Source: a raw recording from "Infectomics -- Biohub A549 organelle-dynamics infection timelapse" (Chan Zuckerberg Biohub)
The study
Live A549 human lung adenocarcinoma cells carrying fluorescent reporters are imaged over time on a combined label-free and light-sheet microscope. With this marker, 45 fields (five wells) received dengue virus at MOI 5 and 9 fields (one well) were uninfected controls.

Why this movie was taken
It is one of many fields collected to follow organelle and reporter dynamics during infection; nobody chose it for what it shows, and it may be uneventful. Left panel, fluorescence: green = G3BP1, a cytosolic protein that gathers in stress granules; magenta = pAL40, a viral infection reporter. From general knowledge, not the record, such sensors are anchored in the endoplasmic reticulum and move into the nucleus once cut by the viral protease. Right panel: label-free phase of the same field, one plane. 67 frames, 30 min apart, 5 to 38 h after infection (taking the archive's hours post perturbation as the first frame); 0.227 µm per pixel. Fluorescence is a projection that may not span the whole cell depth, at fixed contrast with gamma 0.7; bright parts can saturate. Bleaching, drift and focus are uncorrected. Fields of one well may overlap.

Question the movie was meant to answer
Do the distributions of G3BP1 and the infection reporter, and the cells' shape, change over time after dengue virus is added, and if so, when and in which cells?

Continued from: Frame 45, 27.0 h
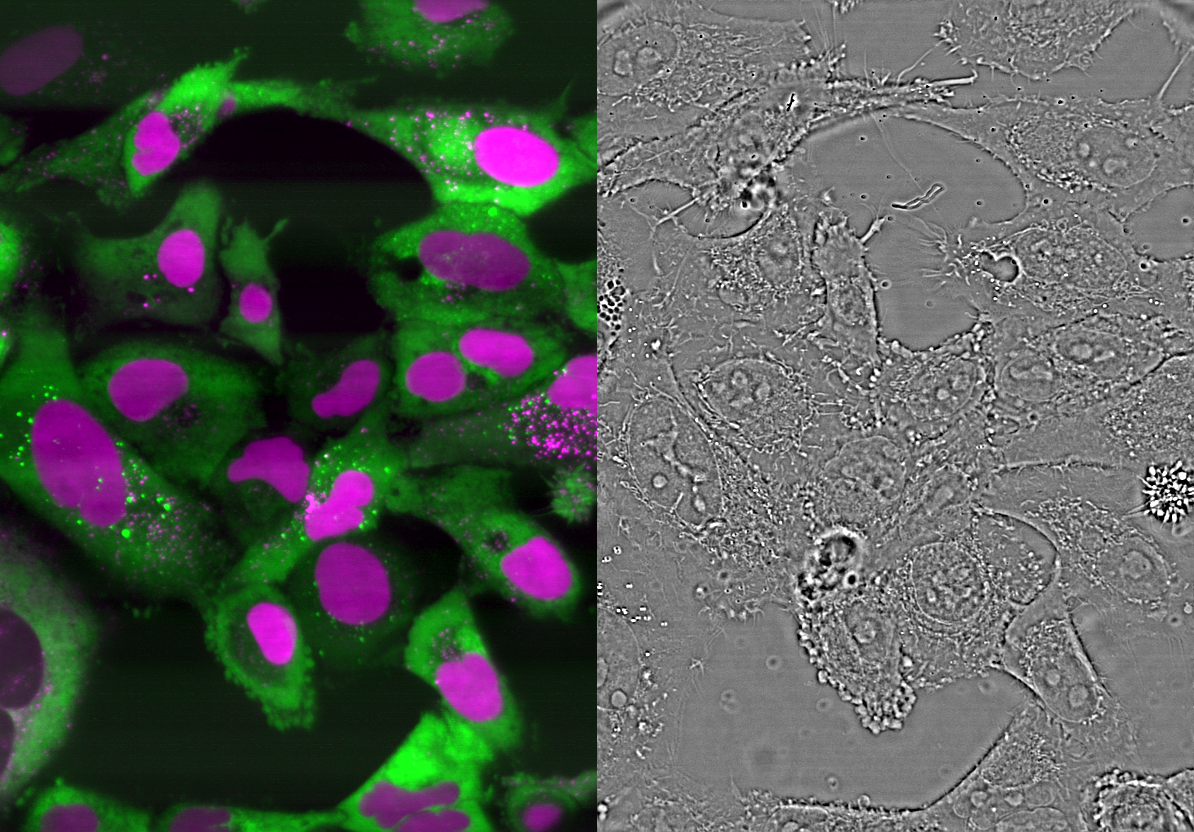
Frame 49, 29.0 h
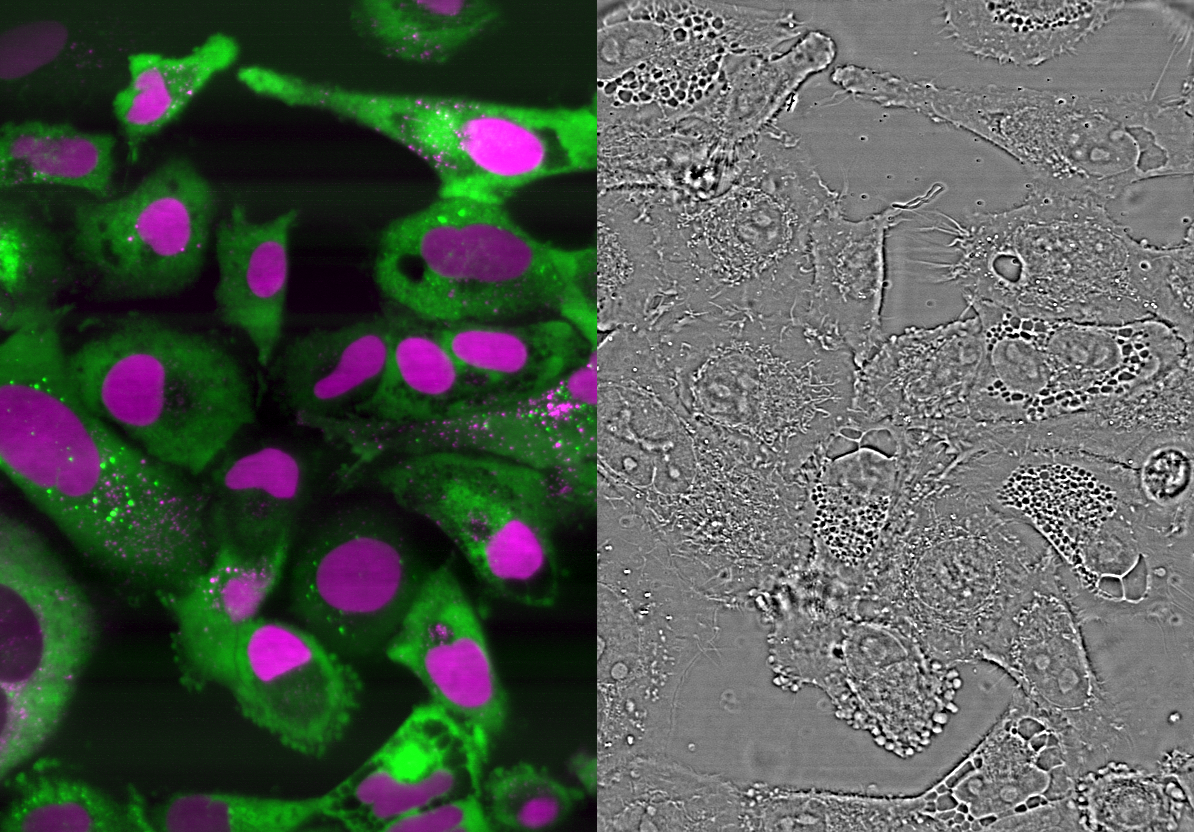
Cells across the field are filling their cytoplasm with vacuoles, the most widespread change in several hours. The high-G3BP1 cell bordering the upper gap and the bright-nucleus cell on the right start by 27.5 h, with G3BP1-free pockets around their nuclei. A high-G3BP1 lower-edge cell with a lobed nucleus follows by 28 h, then a low-G3BP1 daughter and the binucleate cell from 28.5 h, and an upper cell is densely packed by 29 h. Swollen ER or fusing endosomes would fit: Zika virus causes ER-derived vacuoles and paraptosis-like death in other studies [PMC6971992]. Uninfected control fields sampled over these hours show no such vacuoles while another infected well does, so infection is a likelier cause than a medium or osmotic change shared by the plate.

Vacuolation is neither uniform nor clearly lethal. The first cell reduces its pockets by 29 h, and affected nuclei keep pAL40. The lower-edge cell's bright G3BP1 patch is probably cytoplasm crowded between vacuoles.

The left-edge cell keeps its granules without obvious vacuoles, so the two responses can occur separately. The crawling cell loses most foci, and by 29 h its nucleus is smaller and dimmer; overlap, early mitosis or decline are possible.

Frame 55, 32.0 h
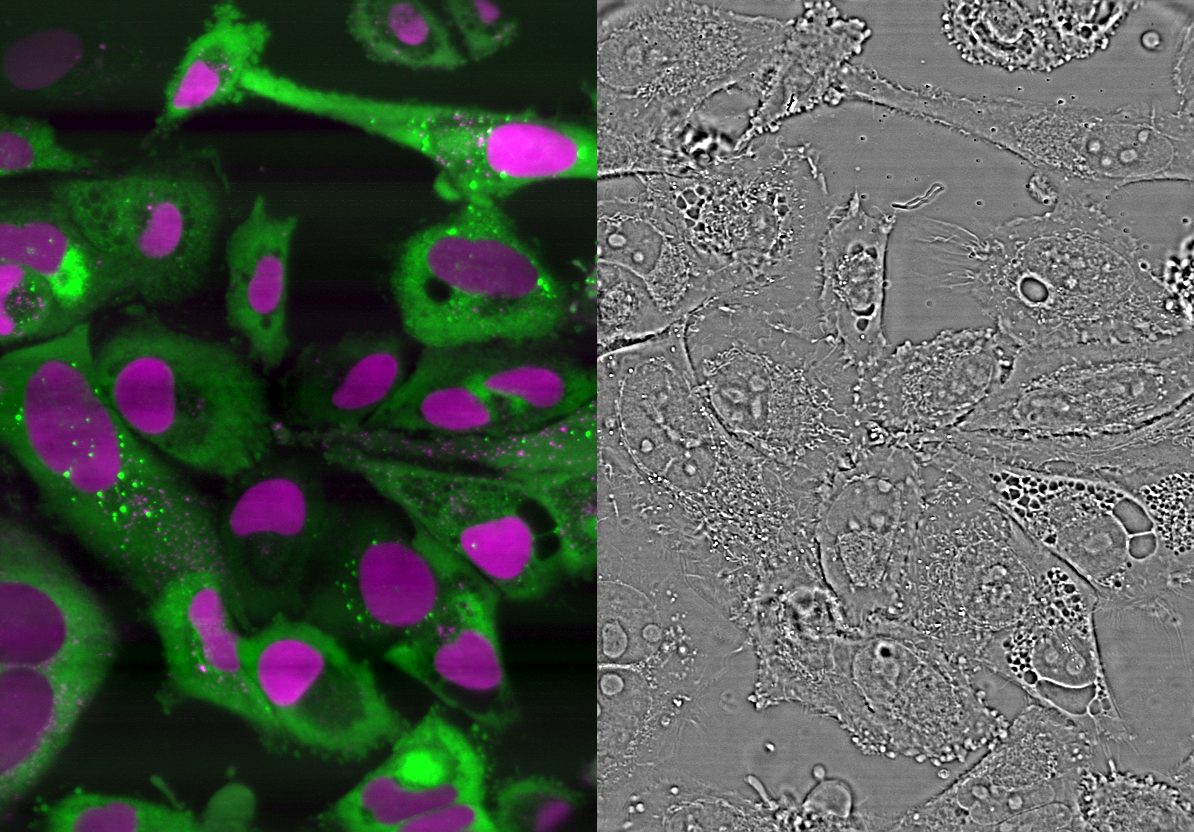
Most vacuolated cells now clear their vacuoles within a few hours, so vacuolation is largely reversible here and paraptosis-like death becomes less likely. By about 30.5 h the two-nucleus cell, the low-G3BP1 daughter, the lower-edge cell and an upper cell have smoother cytoplasm. Others begin later: the smaller daughter of the 26 h division at the gap swells and partly recovers, its larger sister fills by 31.5–32 h, and the cell below the right-hand bright-nucleus cell fills from 30.5 h. This staggering weakens a single medium shock as the cause. The right-hand cell instead enlarges two vacuoles, probably by fusion.

A large binucleate cell at the left edge, whose nuclei had stayed dark under a pAL40 haze, begins to import the reporter from about 31 h. Its two nuclei keep their outlines throughout, so this is late cleavage rather than mitotic mixing.

The vacuolated top cell rounds and shows two pAL40-positive daughters by 31.5 h, so vacuolation did not prevent division.

The low-G3BP1 partner and the former spindle cell, now compact with a single vacuole, both regain perinuclear G3BP1 foci, suggesting recurrent stress. The crawling cell's dim nucleus becomes a clear elongated lobe, favouring overlap or squeezing. The lower-edge cell's G3BP1 patch outlasts its vacuoles, so crowding between them does not explain it. A blebbed, fragmented body, probably apoptotic, appears at the right edge by 31.5 h.

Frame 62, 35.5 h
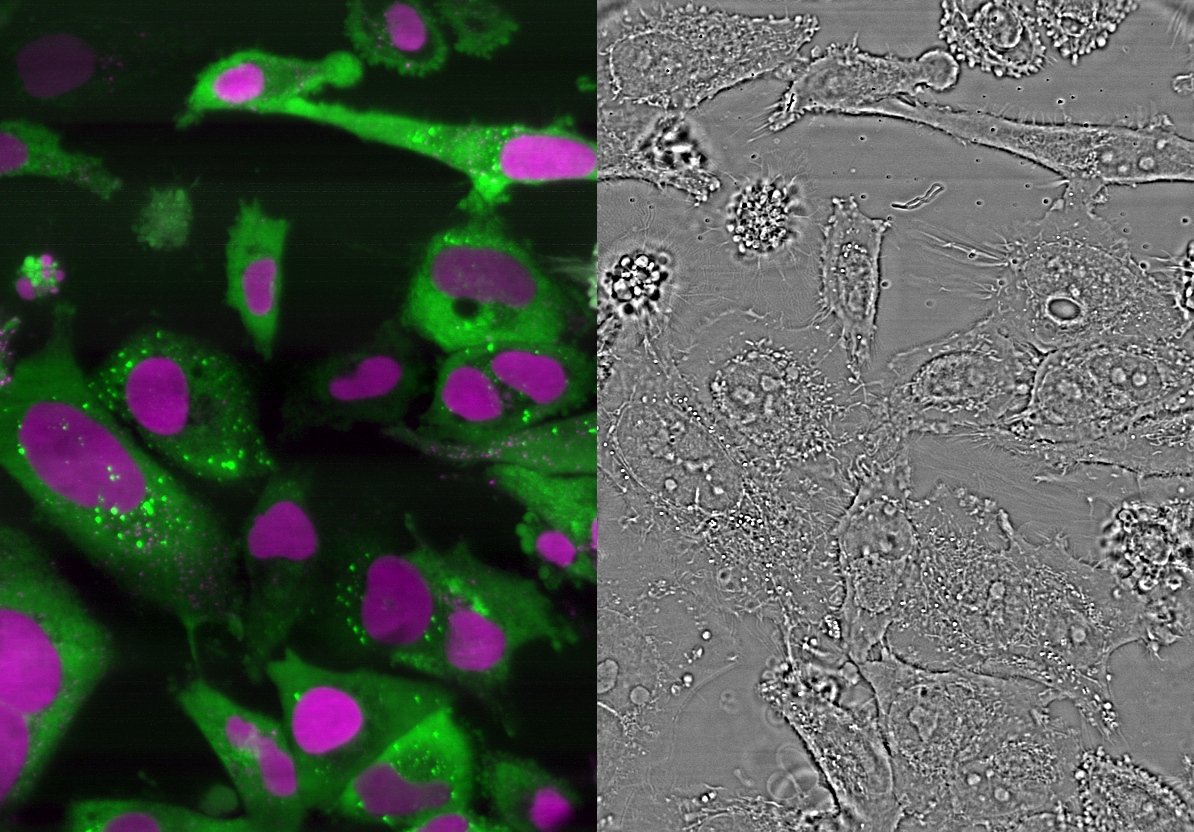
The infected cells diverge sharply: three die while others recover or begin new stress responses. The vacuolated larger daughter of the 26 h division collapses between 33 and 34 h into a refractile, blebbed body that has already lost most pAL40, suggesting rapid nuclear leakage. The left-edge cell with the bright G3BP1 patch follows by 35 h, fragmenting with pAL40 in its pieces, as apoptosis would produce. The right-hand vacuolated cell condenses G3BP1 foci by 34 h, narrows, then becomes a blebbed remnant with a shrunken pAL40 nucleus by 35.5 h. Two deaths after persistent vacuolation revive the possibility of a lethal swelling response, which I discounted too readily.

That cell's lower neighbour clears its vacuoles by 33 h, then gathers perinuclear G3BP1, so vacuolation alone does not fix fate. The cell right of the long-granulated left-edge cell, pAL40-positive and granule-free for a day, switches from diffuse G3BP1 to many foci between 35 and 35.5 h, probably abrupt translational arrest, without an obvious pAL40 jump. The lower-edge cell's bright patch disperses by 33 h, so it was not a fixed aggregate.

The left-edge binucleate cell completes its late response: both nuclei become bright by 35.5 h as its cytoplasmic haze fades.

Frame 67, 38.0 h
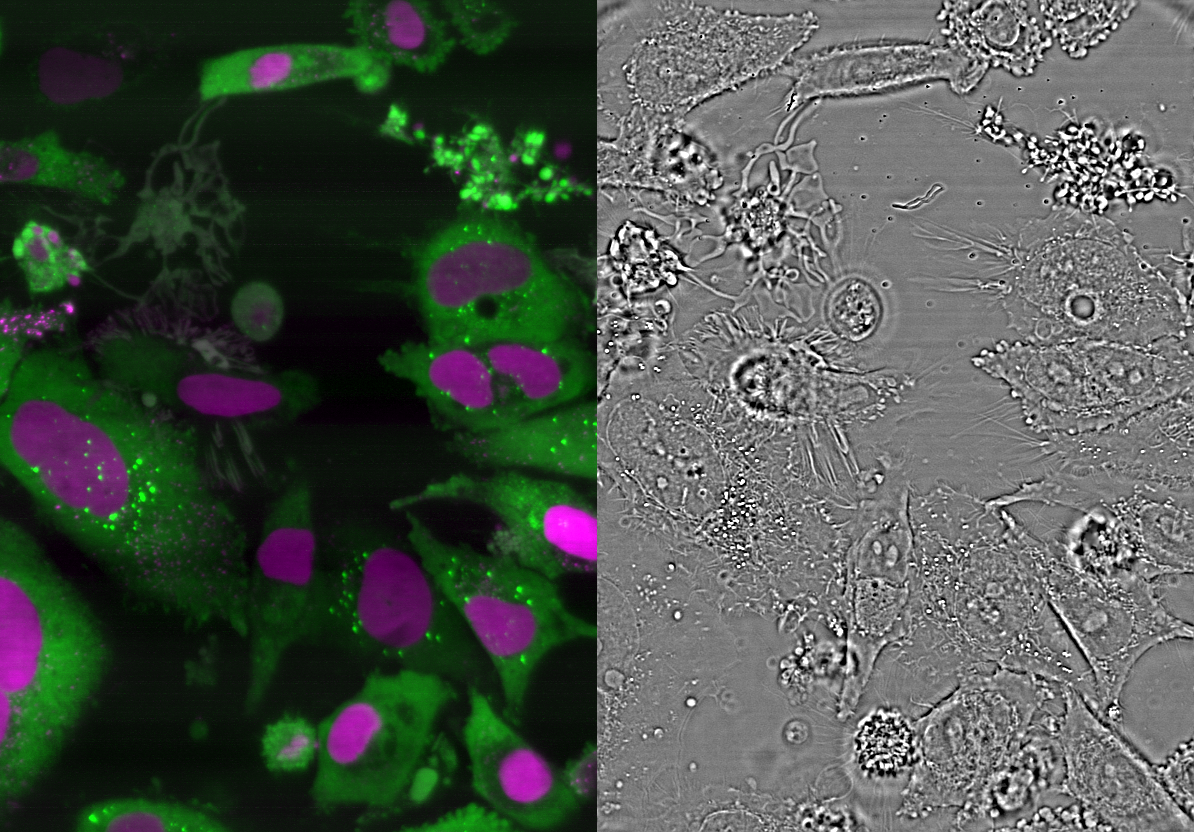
Death now accelerates: at least five cells collapse in 2.5 h, all with nuclear pAL40 beforehand, and they die in different ways. The neighbour of the long-granulated left-edge cell rounds up by 36 h and loses nearly all reporter by 37 h while its body remains in phase, suggesting plasma-membrane rupture. Its abrupt foci were therefore probably part of a terminal decline, rather than simply the translational arrest I proposed. The small gap cell shrinks smoothly and dims from 37 h, also fitting leakage, so both daughters of the 26 h division are lost. By contrast, the high-G3BP1 cell at the upper right becomes a blebbed cluster by 37 h and scatters G3BP1-rich fragments by 38 h, which fits apoptosis. The lower-edge cell that once held the bright G3BP1 patch collapses around 36–36.5 h, and the former crawling cell by 38 h.

G3BP1 foci still do not dictate fate: the left-edge cell keeps its own, and the vacuole-bearing former spindle cell, the longest-stressed cell here, gains foci by 36 h and survives, although its nuclear pAL40 has faded to well under half its early display level. A low-G3BP1 cell stretches into vacated space. Uninfected control fields show no comparable wave of death by 38 h, so late viral injury is the likeliest cause.

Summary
In these dengue-infected A549 cells, viral protease appears progressively to free pAL40 from ER membranes into the nucleus. Most nuclei are dark at 5 h; the first fill from about 8 h, and nearly the whole cluster is positive by 11.5 h. G3BP1 stays diffuse until 12.5–13 h, then condenses into granules in a minority of cells. One cell clears them within about two hours and dies at 20–20.5 h; the spindle cell keeps its granules for about nine hours, loses most, regains them and survives; the left-edge cell keeps its foci from about 22 h to the end. Translational stress is thus probably intermittent and cell-specific.

pAL40-positive cells keep crawling and dividing. In mitosis both reporters mix, and daughter nuclei refill within about half an hour to an hour, most simply by importing reporter already cleaved. Vacuoles spread from 27.5 h and often clear. Isolated deaths at 20.5, 23.5 and 26.5 h, and one at the right edge by 31.5 h, give way to frequent collapse after 33 h, some with apoptotic blebbing and some with smooth loss of reporter. Others survive to 38 h with intact, pAL40-filled nuclei.

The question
Yes, all three change. pAL40 moves from puncta and cytoplasmic haze into nuclei mainly between 8 and 11.5 h (compare 5 and 16 h), in nearly every cell but at different onsets. G3BP1 redistributes later and only in some cells (16, 27 and 38 h), without tracking nuclear pAL40 brightness. Shape changes reversibly with migration, mitosis (20.5 h) and vacuolation, then irreversibly in dying cells, mostly after 33 h (38 h). In two uninfected control fields of the same experiment nuclei stay dark to 38 h, and the sampled frames show no clear stress granules, foamy vacuolation or wave of death, while a second infected well shows nuclear filling, granules and vacuoles on a similar schedule. Infection is therefore the likely cause, and crowding, light exposure or spontaneous leakage are poor explanations. The movie does not report virus directly, so it cannot show which viral step drives each change.

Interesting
1. A large binucleate cell at the left edge holds hazy cytoplasmic pAL40 but keeps its nuclei dark until about 30.5 h; they then fill over about five hours, to 35.5 h, as the haze falls. Both nuclei stay outlined in every frame, so division did not mix the compartments. This suggests late infection, perhaps by virus from neighbours, or late cleavage. I am confident of the relocation, less of its cause. Protease inhibition, a cleavage-resistant reporter and viral staining would test it.

2. Granules pulse, recur or persist among pAL40-positive neighbours, even in a low-G3BP1 cell, and do not predict fate: the first cell to clear them dies, while the longest-stressed spindle cell survives as its nuclear pAL40 fades and its nearest neighbours stay bright. eIF2α phosphorylation may cycle, with viral suppression varying between cells; the fading could reflect reporter turnover after translation falls. I am confident of the dynamics, not the mechanism. Cycloheximide, a PERK or PKR inhibitor, and puromycin labelling of translation would help.

3. Vacuolated cells may recover, divide or die. ER swelling or macropinocytosis could cause this, with failed recovery leading to death. Confidence in a lethal link is low. ER and endosome markers, dextran uptake, and caspase and membrane-integrity dyes would test it.

